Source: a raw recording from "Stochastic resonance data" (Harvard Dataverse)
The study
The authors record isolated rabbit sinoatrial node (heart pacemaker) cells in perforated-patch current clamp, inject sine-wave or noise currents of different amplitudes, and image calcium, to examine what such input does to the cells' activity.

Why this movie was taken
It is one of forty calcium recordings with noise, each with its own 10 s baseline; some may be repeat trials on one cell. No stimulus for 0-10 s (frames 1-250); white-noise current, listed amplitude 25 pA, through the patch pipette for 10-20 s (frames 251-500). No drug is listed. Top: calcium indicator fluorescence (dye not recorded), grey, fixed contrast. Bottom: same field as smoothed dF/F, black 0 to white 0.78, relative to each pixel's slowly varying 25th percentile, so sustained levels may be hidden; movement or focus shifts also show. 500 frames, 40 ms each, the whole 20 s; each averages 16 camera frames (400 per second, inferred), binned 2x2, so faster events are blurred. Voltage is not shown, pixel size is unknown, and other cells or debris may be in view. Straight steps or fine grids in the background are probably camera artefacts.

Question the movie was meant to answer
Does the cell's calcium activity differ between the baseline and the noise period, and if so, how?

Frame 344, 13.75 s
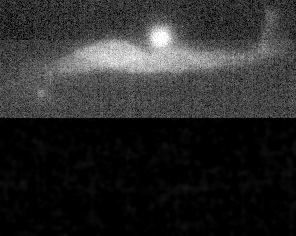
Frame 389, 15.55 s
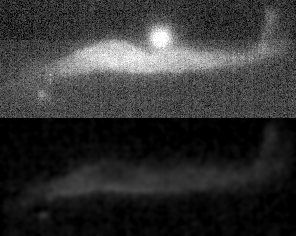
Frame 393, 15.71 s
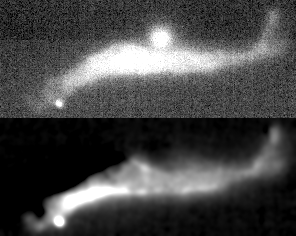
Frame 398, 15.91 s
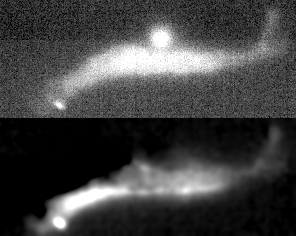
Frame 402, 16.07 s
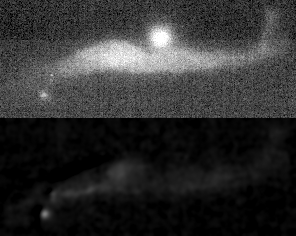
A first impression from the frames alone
Brief calcium events of about a tenth of a beat or less cover most of the cell but do not become beats. Seen: after the first beat the interior brightens by about 1-5% for roughly 0.1 s or less at least six times. The clearest starts as a focal spot at 12.27 s and covers most of the cell one frame later. None was found in the 10 s baseline, and the sphere and background stay steady. Known: spontaneous local releases are normally confined, while L- or T-type channel openings follow voltage over the whole membrane. Inference: these may be failed beats, either releases that recruit neighbours without an action potential or subthreshold depolarisations that open a few calcium channels. A graded intermediate between local release and a full beat would be informative about how noise brings a dormant cell toward threshold.

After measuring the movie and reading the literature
Small cell-wide calcium flickers that stop short of beats
Between the first and second beats of a rabbit pacemaker cell given noise current, calcium rose briefly by 1-3% over part or most of the cell six times without a beat, but other recordings show such flickers without noise too, and the source paper already reports larger calcium releases under noise.

The tests that would settle the cause could not be run: the voltage trace, the noise current and blockers were not available. The one available test of whether noise is needed came out against it.

This pacemaker cell is silent for ten seconds, then beats three times once noise begins. Between beats 1 and 2 its calcium flickers six times: four strong events of 1.6-3.2% and two weak ones of 1.1%. The four strong ones survive three filter widths; the weak ones do not always. Background, sphere and focus term do not follow them. One movement term does exceed its baseline range at frame 351, so slight movement may contribute there. The baseline has no such event; the detector would have caught 99% of 2% events but only a quarter of 1% events. In this one cell the observation stands.

The events reach 3-11% of a beat; the strong ones last 80-160 ms. Three of six cover more than half the interior. A clear spot precedes the spread in one of six, frame 307. One frame later most of the cell is up, seemingly too fast for a calcium wave, but pixel size is unknown and 40 ms averaging can merge separate steps. A small depolarisation recruiting many release sites is my preferred reading, at about even odds. Spontaneous local release recruiting its neighbours is close behind.

Noise is not shown to be the cause. In 578 the rate per quiet second is 0.49 before, 0.53 during and 0.65 after noise. In 574 it is 0.10 before, 1.61 during and 1.36 after, the last from only three events. 576 gives two events and one false, inverted hit. These three movies are probably two cells, and two further movies cannot test it. In 617 and 574 every noise-period event also follows the first beat, so having just beaten is confounded with noise; but 576 has one event before its first beat, and 617 has none after beat 2.

The nearest paper I opened is the source itself. It reports that noise enlarges coupled subthreshold voltage and calcium fluctuations in dormant cells and shifts local releases to larger sizes in 5 of 5 cells. Waking guinea-pig cells show similar synchronisation. What is left is small: discrete sub-beat events between beats, and similar events without noise in two other recordings. Aligning the 400-per-second frames with the deposited voltage would show whether depolarisation or release comes first.

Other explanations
1. Spontaneous local release recruiting neighbours, noise incidental (about 35%). For: focal start at f307; events without noise in 578 and after noise in 574, several spreading over 2-4 frames like small waves. Against: clean baseline in 617; whole-cell rise at f308.
2. After-beat state, compatible with either of the above: the first beat after long rest changes stores or voltage. For: 6 of 6 events in 617 and 11 of 11 noise-period events in 574 follow the first beat; 574 flickers at a similar rate after noise. Against: none after beat 2 in 617; 576 has one event (f203) before its first beat. All five tested events in noise by chance p=0.014; all in the beat 1-2 gap given noise p=0.06 (post hoc, assumes independence).
3. Pure subthreshold channel entry without release (about 10%). For: fast spread at f308. Against: bright foci.
4. Lamp, focus or movement artefact (under 5%). Against: flat background, sphere and focus term. For: gradient term z 5.2 at f351.

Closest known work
Nearest: PMC13174630 (opened): same dataset; larger, more synchronised sub-beat releases under noise. Left over: discrete events between beats 1 and 2 in one cell, and that similar events occur without noise in 578 and after noise in 574.
PMC8063038 (opened in passages): dormant guinea-pig cells waking under beta-stimulation show larger, more synchronised releases with small action potentials. Other trigger and species.
PMC8997967 (opened in passages): Cav1.3 needed to synchronise local releases in dormant mouse cells; no noise.
PMC5612473 (opened in passages): line-scan measurement of diastolic releases in guinea-pig cells; only a measurement definition was returned.
PMC5500000 (abstract only): 2D detection of local releases in beating cells.

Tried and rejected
First regions of interest sat partly off the cell; replaced by a segmented mask. Automatic masks in 574, 576 and 578 picked neighbours or background; replaced by activity masks with ring controls. First counts (578: 5/4/5; 574: 1/12/3) were replaced by ring-subtracted counts per quiet second; the 2.1% baseline hit in 576 then vanished, its ring having risen 1.2%. Dips before beat 2 (frames 382-387, z to -9.8) were not interpreted. A single fixed initiating site (x142,y54, active at 266 and 307) was rejected as a rule, since 326, 351 and 376 peak elsewhere. The earlier wording that the shift controls were flat was too strong.
Processing: the events are in the top panel, so the moving dF/F baseline did not make them. Averaging 16 camera frames into 40 ms, and possible time filtering by the depositors, cannot create cell-only rises but can blur them, lengthen them and merge a fast wave or successive releases into one "cell-wide" frame. The whole 20 s was used, so excerpting is not an issue; out-of-focus light may enlarge apparent coverage.

